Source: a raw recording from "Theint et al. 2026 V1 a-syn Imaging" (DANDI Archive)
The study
Lewy body dementias involve alpha-synuclein aggregates in cortical neurons and impaired visual perception. The authors injected primary visual cortex (V1) of Thy1-jRGECO1a mice with alpha-synuclein pre-formed fibrils, which seed aggregates, or a control solution, then imaged the awake mice through a cranial window over the following months.

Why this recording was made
It is one of many sessions of spontaneous or visually evoked activity. Mouse 122, awake and head-fixed, 4 months after injection; the file does not say which injection it got. Two-photon imaging of upper-layer V1; depth not given. jRGECO1a is a red calcium indicator that brightens in neurons and their processes when they fire; it does not report aggregates. Left: fluorescence. Right: same field, dF/F above each pixel's 30th percentile in this clip, black 0% to white +60%; faint flickering grain is photon noise. By protocol, gratings drifting in one of 8 directions were shown to the opposite eye for 1 s, with 3 s of gray between; onsets and directions are not in the file. A 59.6 s excerpt, 150 frames, each averaging 4 raw frames (0.4 s), so fast events are blurred. Aligned in-plane; depth motion and bleaching uncorrected. Pixels 1.1 µm; view may be rotated or mirrored.

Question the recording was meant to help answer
Does alpha-synuclein pathology in cortex affect spontaneous and visually evoked neuronal activity, and how?

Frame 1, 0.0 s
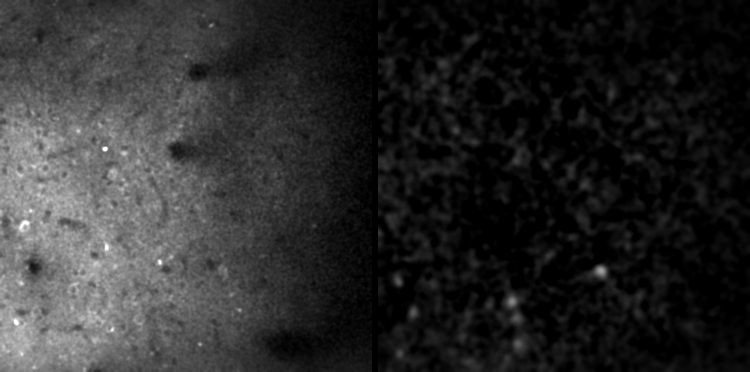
This is a patch of upper-layer V1 in an awake mouse, where pyramidal neurons lie among dense neuropil of dendrites, axons and synapses. When a Thy1-jRGECO1a neuron spikes, voltage-gated channels admit calcium, which binds the sensor and brightens it until the calcium is cleared. In V1 of lightly anaesthetised mice of this type, somatic signal halved within 0.11–0.18 s after a grating (PMC6181368), so a cell can go dark in one 0.4 s step. Sensory input from the opposite eye, relayed through thalamus, and recurrent excitation drive these cells, while interneurons keep firing sparse and help shape direction tuning. The recording asks whether seeded alpha-synuclein changes that balance, as it did in somatosensory cortex, which became hyperreactive after striatal seeding (PMC8643497); this mouse's injection is unknown.

At this moment the network is mostly quiet. One compact site is clearly above its own baseline, with a smaller cluster of two or three weaker ones some distance away; their size fits somata, though dendrites crossing the plane could look similar after smoothing. The neuropil shows no coordinated rise. Labelled neuropil gives the diffuse fluorescence; dark patches and thin curved gaps are probably vessels, and small dark holes unlabelled somata or nuclei. Brilliant puncta without matching dF/F are probably not firing: jRGECO1a accumulates in lysosomes as non-responsive puncta (PMC4846379).

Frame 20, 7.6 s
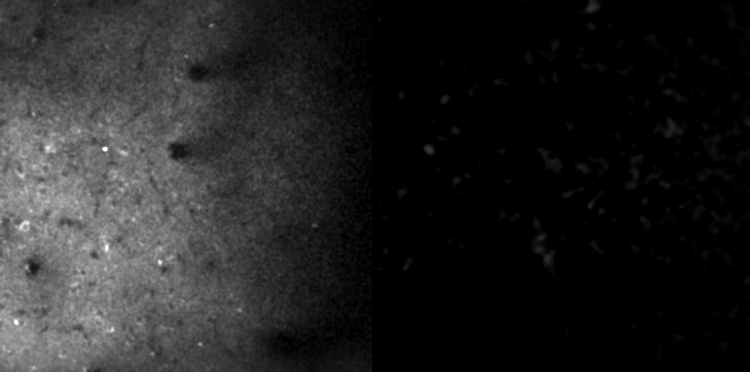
The neurons fire sparsely and in turn, and twice the whole patch joins a shared rise before falling silent. A pair of lower neighbours is bright from 0.4 to 1.2 s. At 1.6 s the neuropil jumps to about 11% above baseline and many somata brighten together; this shared signal ebbs by about 3 s. Single strong somata stand out at 2.4 and 2.8 s, another at 4.4–4.8 s, and two elsewhere at 5.2 s during a second, weaker rise. Several match rings or spots that brighten in raw fluorescence, so these are probably cell bodies firing short bursts. One central cell active at 0.8–1.6 s peaks again at 2.8 s and fades over the next second.

Between 6.0 and 6.8 s patch fluorescence drops from above baseline to about 11% below it. Small dark holes and bright puncta stay as sharp as before, so this is probably a real drop in shared synaptic and dendritic activity rather than the tissue leaving the plane. One upper soma fires alone over the silence at 7.2 s and has largely faded by 7.6 s. The two rises are 3.6 s apart, close to the 4 s grating cycle, but grating timing is unknown.

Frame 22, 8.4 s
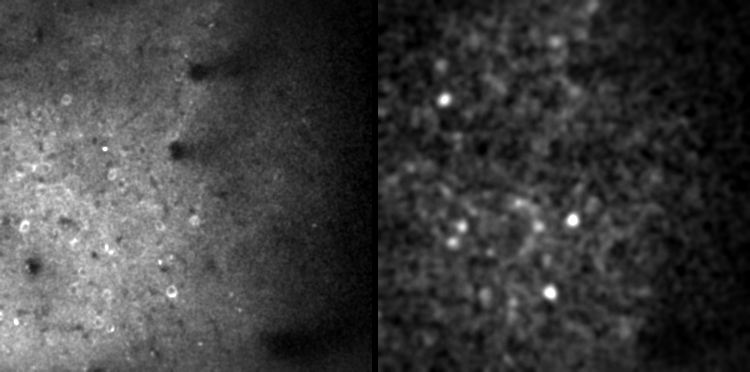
The network shifts from near silence to shared activity: several pyramidal neurons fire within the same second and the neuropil rises across most of the patch. A neuron near one edge of the group is already strong at 8.0 s. Two others are moderately bright at 8.0 s and very bright by 8.4 s, when a neighbouring pair also joins, so recruitment is staggered. The strongest sites coincide with rings in raw fluorescence, confirming somata: the sensor carries a nuclear export signal in these mice (PMC6181368), so it fills cytoplasm and spares the nucleus, which supports reading some small dark holes as nuclei.

The rings become visible because those cells' calcium has risen; the small holes and puncta around them have not changed sharpness, so the tissue need not have moved. A few cells strengthening far more than their neighbours also points to firing. Shared drive could be a grating activating cells tuned to its direction, or arousal; without stimulus times these cannot be separated.

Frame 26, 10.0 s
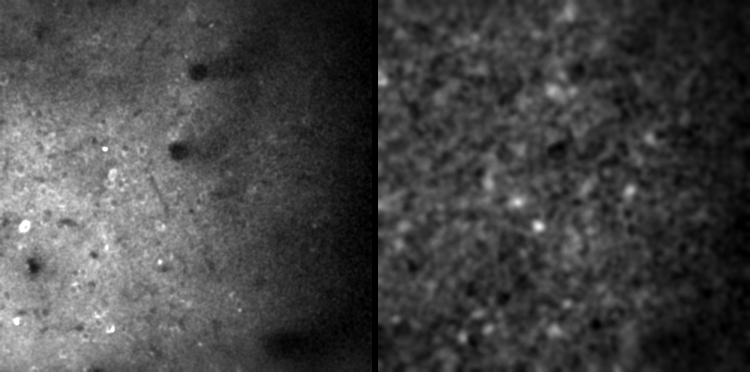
Activity passes quickly from the first group to other neurons while the neuropil stays raised. At 8.8 s one of the two strongest cells is fading, while one member of the neighbouring pair strengthens, a third site lights up in line with them, and a distant neuron fires strongly. By 9.2 s that distant cell is by far the strongest, and the group's firing has probably stopped, leaving calcium to be cleared. The neuropil only dips, from about 12% to 9% above baseline.

At 9.6 s the neuropil rises again to about 18%, the highest so far, and stays high at 10.0 s, but few somata stand out. Two central sites persist, whereas several others that appeared at 9.6 s fade. Diffuse signal with few bright cells would fit widespread activity in dendrites and axons, driven by a new input or by arousal. In other work the neuropil of mouse V1 responds to gratings more reliably than neighbouring somata (PMC5519560). Small dark holes keep their contrast through these steps, so motion in depth is not needed to explain either the somatic losses or the diffuse rise.

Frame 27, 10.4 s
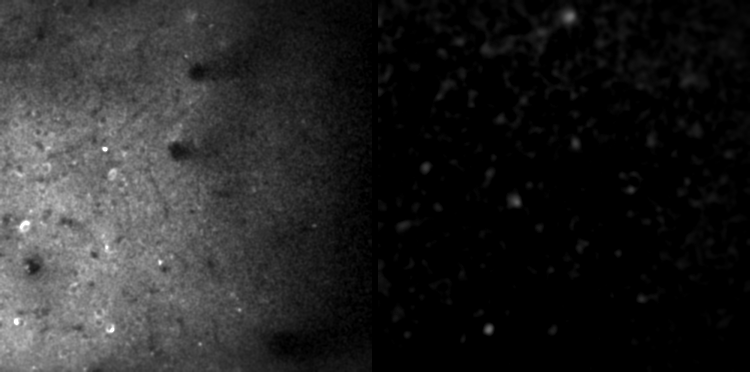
Shared activity ends abruptly across the whole patch, most probably because the input driving it has stopped. Mean fluorescence falls from about 15% above baseline to 3% below it within one 0.4 s step. That speed is within the sensor's reach: a half-decay of 0.11–0.18 s, as reported for these mice (PMC6181368), would remove most of the signal in that time. Small dark holes stay equally sharp, and bright puncta do not dim with the tissue around them, so neither a shift in depth nor lower excitation light explains the fall. Ending just below baseline hints that ongoing input also fell, perhaps through inhibition.

One of the two strong central sites disappears together with its ring, as expected when a cell stops firing and its cytoplasm dims. Its partner persists more weakly, fitting calcium clearance or a little continued firing. A soma-sized site near one edge stands out against the fall and brightens in raw fluorescence, so that neuron probably fires on. The fall comes 4 s after the one near 6.4 s, matching the grating period, though onsets are unknown.

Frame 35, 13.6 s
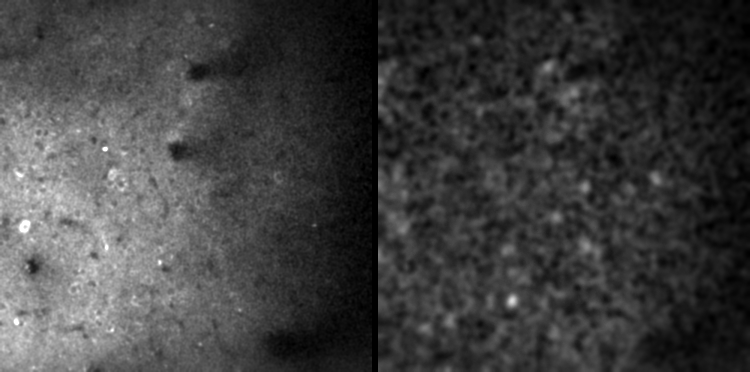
The network passes through about two seconds of quiet, then into another broad rise. Neuropil is almost silent at 10.8 s, where patch fluorescence reaches about 9% below baseline, and apart from a faint rise at 11.6 s stays low through 12.4 s. A low that lasts this long, with fine tissue structure unchanged, fits a genuine drop in synaptic drive. One neuron fires alone against this background: its ring brightens at 12.0 s, peaks at 12.4 s and is nearly back to baseline by 13.2 s, fitting a short burst without recruitment of its neighbours.

By 13.2 s neuropil is raised and several scattered cells are bright together. At 13.6 s the neuropil is higher still, yet most have faded and one strong site persists, so somatic firing probably was brief. Broad rises peaking at 1.6, 5.2, 9.6 and 13.6 s roughly fit the 4 s grating cycle, and shared input arriving with each grating is the simplest explanation. Not every rise fits, since the neuropil was already high at 8.4–8.8 s, and grating onsets are unknown.

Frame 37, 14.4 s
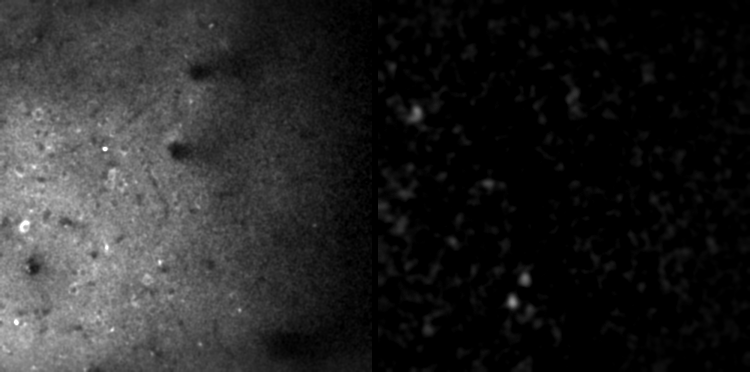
A few neurons stay active as the neuropil falls from a broad rise to near baseline. A neuron near the edge of the patch brightens strongly at 14.0 s, where a clear ring appears in raw fluorescence. Lower in the patch, two neurons join the one already active at 13.6 s to form a close trio. By 14.4 s one of the trio is lost, the edge neuron is weaker, and the other two remain clear, one of them matching a visible ring. Neighbours firing together could share input or tuning, but one coincidence cannot show that.

The neuropil eases at 14.0 s, then loses about 10 points of dF/F in one 0.4 s step. This nearly repeats the fall at 10.4 s, exactly 4 s earlier, again with holes and puncta as sharp as before. Withdrawal of grating-driven input is the likeliest cause, because it should recur on the grating cycle; arousal or movement linked to each stimulus could do the same. Screen light reaching the detector is unlikely: the loss is proportional to local brightness, whereas stray light would add or remove the same amount everywhere.

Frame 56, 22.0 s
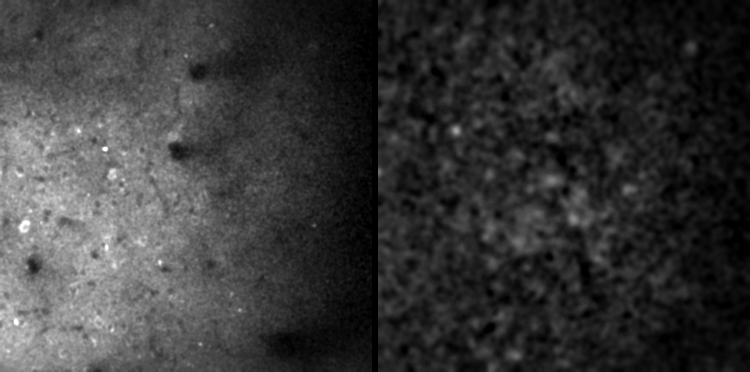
The network is following a cycle of about 4 s, while the neurons that fire differ from one cycle to the next. The neuropil is almost silent again at 18.4–19.2 s, with patch fluorescence about 13% below baseline at 18.8 s. With the lows beginning near 6.4, 10.4 and 14.4 s, this favours grating-locked drive, or arousal locked to the stimulus, over spontaneous fluctuation. Screen light fits poorly, because added light should raise dF/F most where tissue is dim, yet the broad rises at 16.8 and 22.0 s fade toward the dim side.

One upper soma fires at 15.2 s in otherwise silent neuropil, as the same cell did at 7.2 s. One trio neuron, dark at 14.8–15.2 s, brightens again at 15.6–16.0 s, so it fired a second time. Other somata stand out within the 16.8 s rise, a single strong site at 19.6–20.0 s, an edge neuron at 20.8 s and two more cells at 21.2 s. Changing gratings could recruit differently tuned cells. At 22.0 s central neuropil is raised with few sharp somata, probably dendritic and axonal activity or cells out of focus. One small site from 16.8 s reappears.

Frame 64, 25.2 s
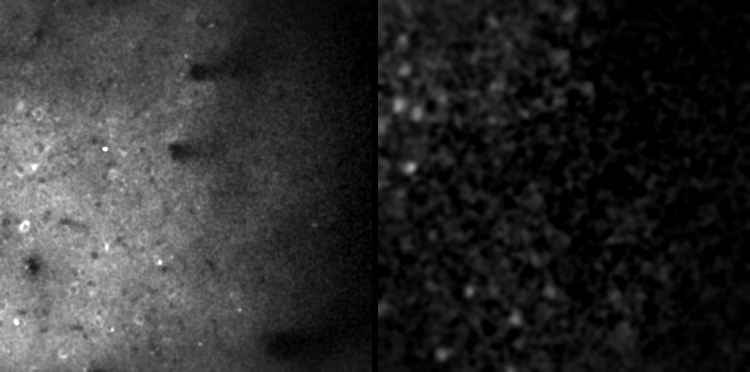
The network falls silent again, then single neurons fire in succession. Neuropil collapses between 22.0 and 22.4 s, the fourth such fall spaced 4 s apart since 10.4 s, which strengthens the case for a stimulus-locked cause. It is shallower than the earlier ones, reaching only just below baseline. Several larger rings, the small holes and the bright puncta remain equally clear, so the tissue kept its plane.

One central soma fires strongly at 23.2 s, its ring brightening, and fades by 23.6 s as a neuron near the patch edge takes over. That neuron declines by 24.4 s and brightens again by 25.2 s, suggesting a second burst. Another cell peaks at 24.0 s with a weaker neighbour, then others nearby join. This local cluster could share input; the new rings there are what firing should reveal in cells that are dim at rest.

By 25.2 s neuropil is modestly raised around the cluster, by about 5%, and less so beyond the vessels, by about 2%. Local input to the active part of the patch, or uneven signal quality toward the dim side, could produce that difference.

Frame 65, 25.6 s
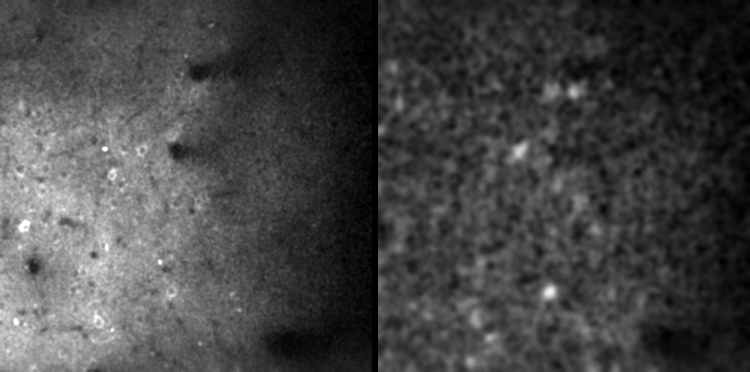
The neuropil signal rises across the whole patch within one 0.4 s step, by about 15% and equally beyond the vessels, while a different set of neurons stands out. One lower soma, weak at 25.2 s, becomes the strongest site and has a clear ring in raw fluorescence, so it probably fired. A central cell beside the lower vessel also brightens as its ring appears, as does a pair beside the upper vessel.

Widespread synaptic and dendritic activity is the likeliest source of so uniform a rise. With the active cells set aside, the fine texture of the tissue changes no more here than between other successive frames, so a return from another depth is not needed, though a shift of a micron or two cannot be excluded. The cells of the 23–25 s cluster go dark in the same step. That is fast, but within the sensor's reported decay if their firing stopped.

The rise fits the 4 s cycle, as at 9.6 and 13.6 s, so grating-driven input probably causes it, with the population switching from a local cluster to a shared response.

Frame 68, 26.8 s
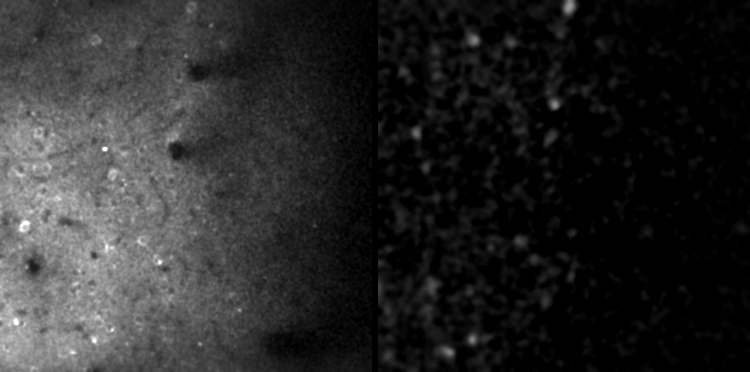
The network holds its broad rise for one more step, then falls nearly silent as a few neurons stay active. At 26.0 s the central neuron beside the lower vessel strengthens while a neighbouring ring stays steady, and it remains strong at 26.4 s, so it probably kept firing for over a second. Several other small sites join briefly, and the lower soma's signal becomes elongated, perhaps because an adjacent cell joins, before fading by 26.4 s.

The neuropil then falls in two steps, reaching near baseline by 26.8 s and lowest beyond the vessels. This falls at or just after the next expected 4 s low, so the cycle holds but is not exact. The graded loss suggests that shared input waned over several hundred milliseconds here rather than stopping at once as in earlier cycles. Two upper neurons appear with new rings at 26.4 s and further rings emerge by 26.8 s, while the central ring dims with its signal. Holes and puncta stay sharp throughout, so these exchanges are best read as some cells starting to fire as others stop.

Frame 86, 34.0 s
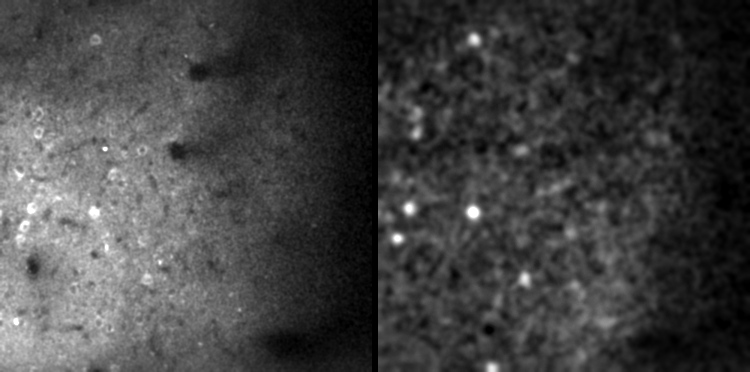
The network passes from near silence, with one or a few neurons active at a time, through one shared rise into another in which several fire together. Neuropil is low at 28.0 s, rises to about 8% at 29.6–30.0 s, where the central neuron of 25.6–26.4 s fires again, and collapses by 30.4 s. That rise and fall keep the 4 s spacing of the earlier ones. The low at 28.0 s lies late in its cycle, after a trough that stayed shallow.

Some cells are reused. A bright lower cell active at 28.0 s falls back to baseline and rises again by 32.8 s, as does the neuron between the vessels, strong at 29.2 s. Repeated activity could reflect shared tuning or spontaneous recurrence. One central cell brightens by 32.4 s and remains very bright at 34.0 s while its neighbours change. With a sensor this fast, that means it fired repeatedly or continuously for more than a second.

By 34.0 s both reused cells are lost, while new sites appear with new rings at the patch edge and lower down, and neuropil is higher still, about 13%. The exchange fits different neurons being recruited as shared drive grows.

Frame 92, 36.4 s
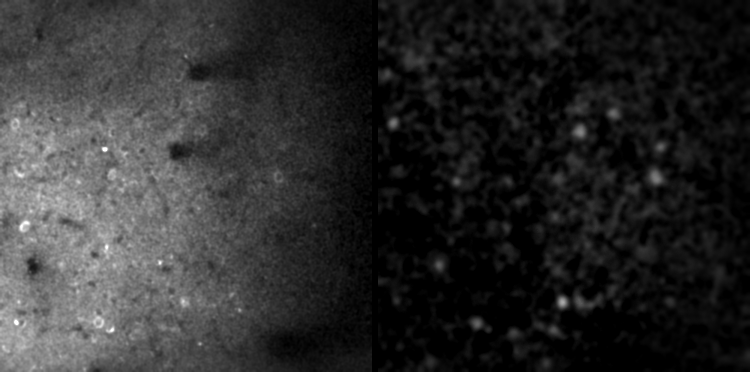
The network winds down from the shared rise, with one more surge, and single neurons then fire against a falling background. The long-active central neuron outlasts its neighbours through 34.8 s and is much dimmer by 35.2 s. With a half-decay of 0.11–0.18 s reported for this sensor in these mice (PMC6181368), that loss is what one silent step should produce.

At 35.2 s neuropil recovers to about 13% and several lower neurons fire together, one of them the strongest site in the patch. It and a close neighbour fade by 35.6–36.0 s. The clearest single burst comes from another lower neuron: its ring is already visible at 35.6 s with moderate dF/F, brightens strongly at 36.0 s, and remains visible as the signal fades by 36.4 s.

Neuropil only eases at the 34.4 s low predicted by the 4 s series, and is near silent at 36.4 s instead, lowest in the brighter half of the patch. So one cycle's silence is missed or delayed. Spontaneous activity or arousal may have carried firing past the end of the shared input.

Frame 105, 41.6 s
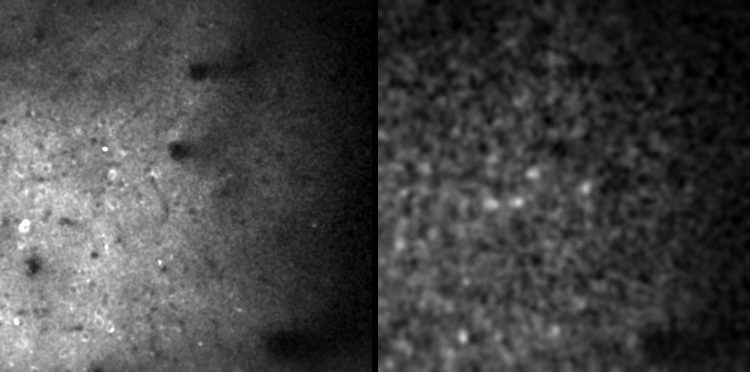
The network stays mostly quiet, with a few neurons active, before another broad rise in shared activity. Neuropil is almost silent at 37.2 s and from 39.2 to 40.4 s, with a modest rise peaking at 38.4 s. One lower neuron stands out at 37.2 s and weakens at 37.6–38.0 s. It then brightens with a close neighbour at 38.8 s; both remain weakly active at 39.6–40.0 s, nearly vanish at 40.4 s and are strong together again at 40.8 s. This is the same pair that was active at 0.4–1.2 s. Joint bursts, separated by returns toward baseline and recurring after 37 s, suggest shared local input or similar tuning. An edge neuron fires strongly and alone beside them at 38.8–39.2 s.

By 41.6 s the pair and its rings are gone, several central sites appear, mostly without clear rings, and neuropil is raised broadly to about 15%, most in the brighter half. Widespread dendritic and axonal activity is the likely source, since holes and puncta around the lost pair stay sharp. The timing matches the 4 s phase of the rises at 9.6, 13.6 and 25.6 s, so the cycle has resumed, though the prolonged 39.2–40.4 s low is longer than its predecessors.

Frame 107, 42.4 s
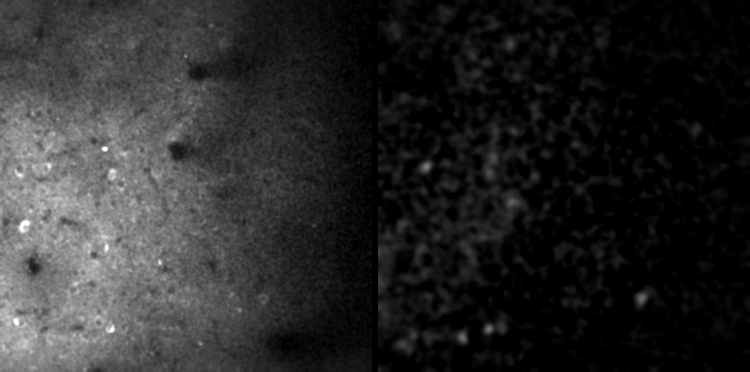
The network holds its broad rise for one more step, then falls almost silent as a few neurons stay active. The clearest firing comes from a lower neuron: its ring is already visible at 41.6 s, and its signal strengthens sharply by 42.0 s while the surrounding neuropil does not, fitting a short burst. Most of the central sites fade meanwhile, and the neuron beside the lower vessel that joined earlier rises appears and disappears with its ring, probably another brief burst.

Between 42.0 and 42.4 s mean patch fluorescence loses about 13 points of dF/F, most completely toward the dim side, and the bursting cell dims. Small holes and bright puncta are unchanged, and a neuron on the dim side keeps both its ring and its signal, so the plane was held and the fall is probably the end of shared input.

This low returns to the 4 s series seen from 10.4 to 30.4 s, and the rise before it lies on the same phase. Together they strengthen stimulus-locked drive, though the irregular cycle between 34 and 36 s shows that other activity is superimposed.

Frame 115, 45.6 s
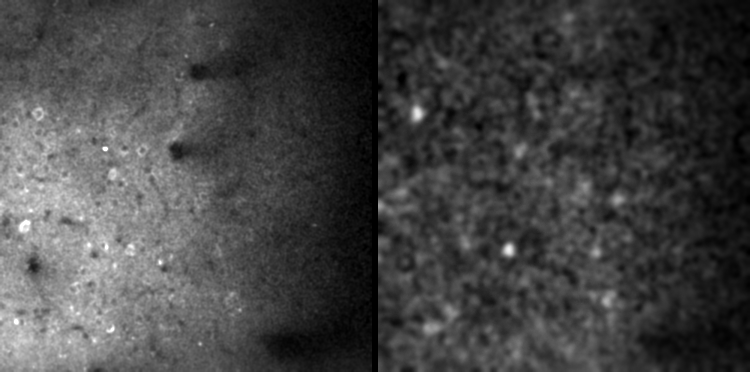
The network drops into silence, recovers weakly, falls quiet again, and then enters a broad rise. At 42.8 s nearly all neuropil and somatic signal is lost, with patch fluorescence about 8% below baseline, though several large rings remain and the fine structure of the tissue is unchanged. This is one of the regular deep lows, similar to that at 10.8 s.

One neuron near the patch edge, the same one that fired at 14.0 s, brightens at 43.6 s, peaks at 44.0 s, falls back by 44.8 s and is strong again at 45.2–45.6 s. That fits repeated bursts. At 45.2 s a lower soma fires strongly and is mostly faded by 45.6 s, and the cell beside the lower vessel weakens while its ring stays sharp, as expected from calcium clearance. A central soma then becomes strongest as its ring lights up.

The 45.6 s rise matches the 4 s phase of 41.6 s, supporting stimulus locking. The second low at 44.4–44.8 s falls just before it, as would happen if the patch rests between gratings and responds to each.

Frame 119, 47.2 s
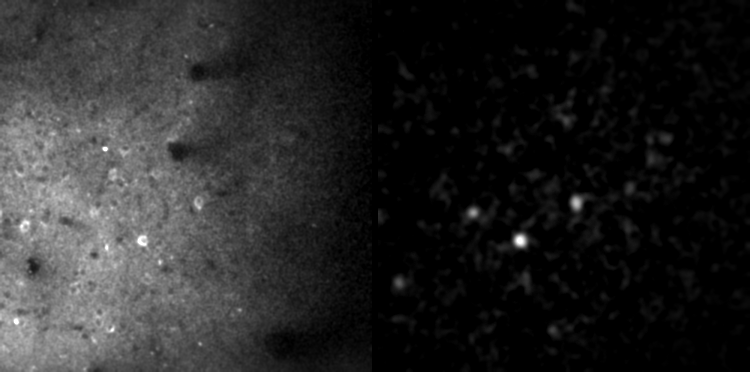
The network's broad rise fades over about a second, leaving a few active neurons in almost silent neuropil. An edge-side neuron brightens at 46.0 s and is back near baseline by 46.8 s while its ring stays visible, fitting a short burst followed by calcium clearance.

The central soma from 45.6 s fades by 46.4 s, then an immediate neighbour takes over. Its ring is already visible at 46.8 s and brightens strongly by 47.2 s as most other sites weaken, so it is firing against the trend of the patch. Another central neuron is also strong at 46.8 s and persists, and the central cell of 32–35 s is moderately active beside them.

The neuron active near the patch edge since 43.6 s dims step by step from 46.0 s and is gone by 47.2 s. A graded fade, shared with the neuropil, fits waning input better than a cell slipping out of plane. The silence is deepest here at 47.2 s, 4.4 s after the 42.8 s trough, which loosely supports a recurring cycle, not precise stimulus locking.

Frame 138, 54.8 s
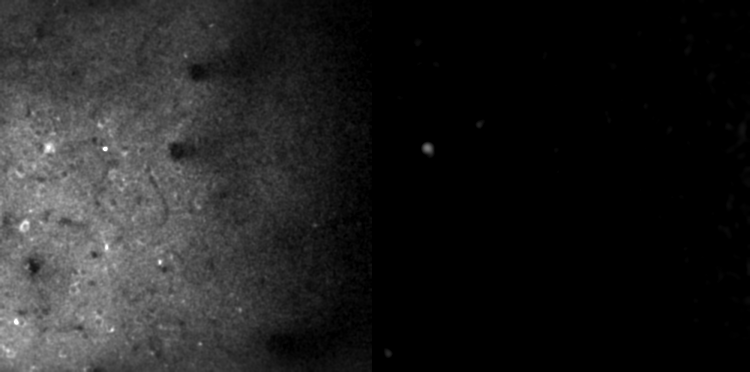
The network passes through several shared rises and two abrupt silences. From 48.0 s neuropil and scattered somata brighten together, with two central neurons and a close neighbour strongest. A lower neuron that joins at 48.4 s stays strong to 50.4 s with its ring visible, after its brighter central neighbour has faded, and is lost by 50.8 s. Another rise peaks at 50.0 s, then loses about 14 points of dF/F in one step, and at 50.8 s one lower edge soma fires alone over silent neuropil. Another central neuron, active from 46.8 to 48.4 s, is dark at 49.6 s and very bright at 51.2–52.4 s, fitting repeated firing; it is the long-active cell of 32–35 s.

By 53.2–53.6 s neuropil is broadly raised again. It then collapses, and at 54.8 s almost the whole patch is about 11% below baseline. Holes, puncta and the thin capillary-like gap look as they did earlier, so the silence is probably real. One upper soma lights up in it, the cell that also fired in silent neuropil at 7.2 and 15.2 s; it may respond to the end of the stimulus.

Lows at 42.8, 47.2, 50.8 and 54.8 s average 4 s apart, strengthening a stimulus-linked cycle.

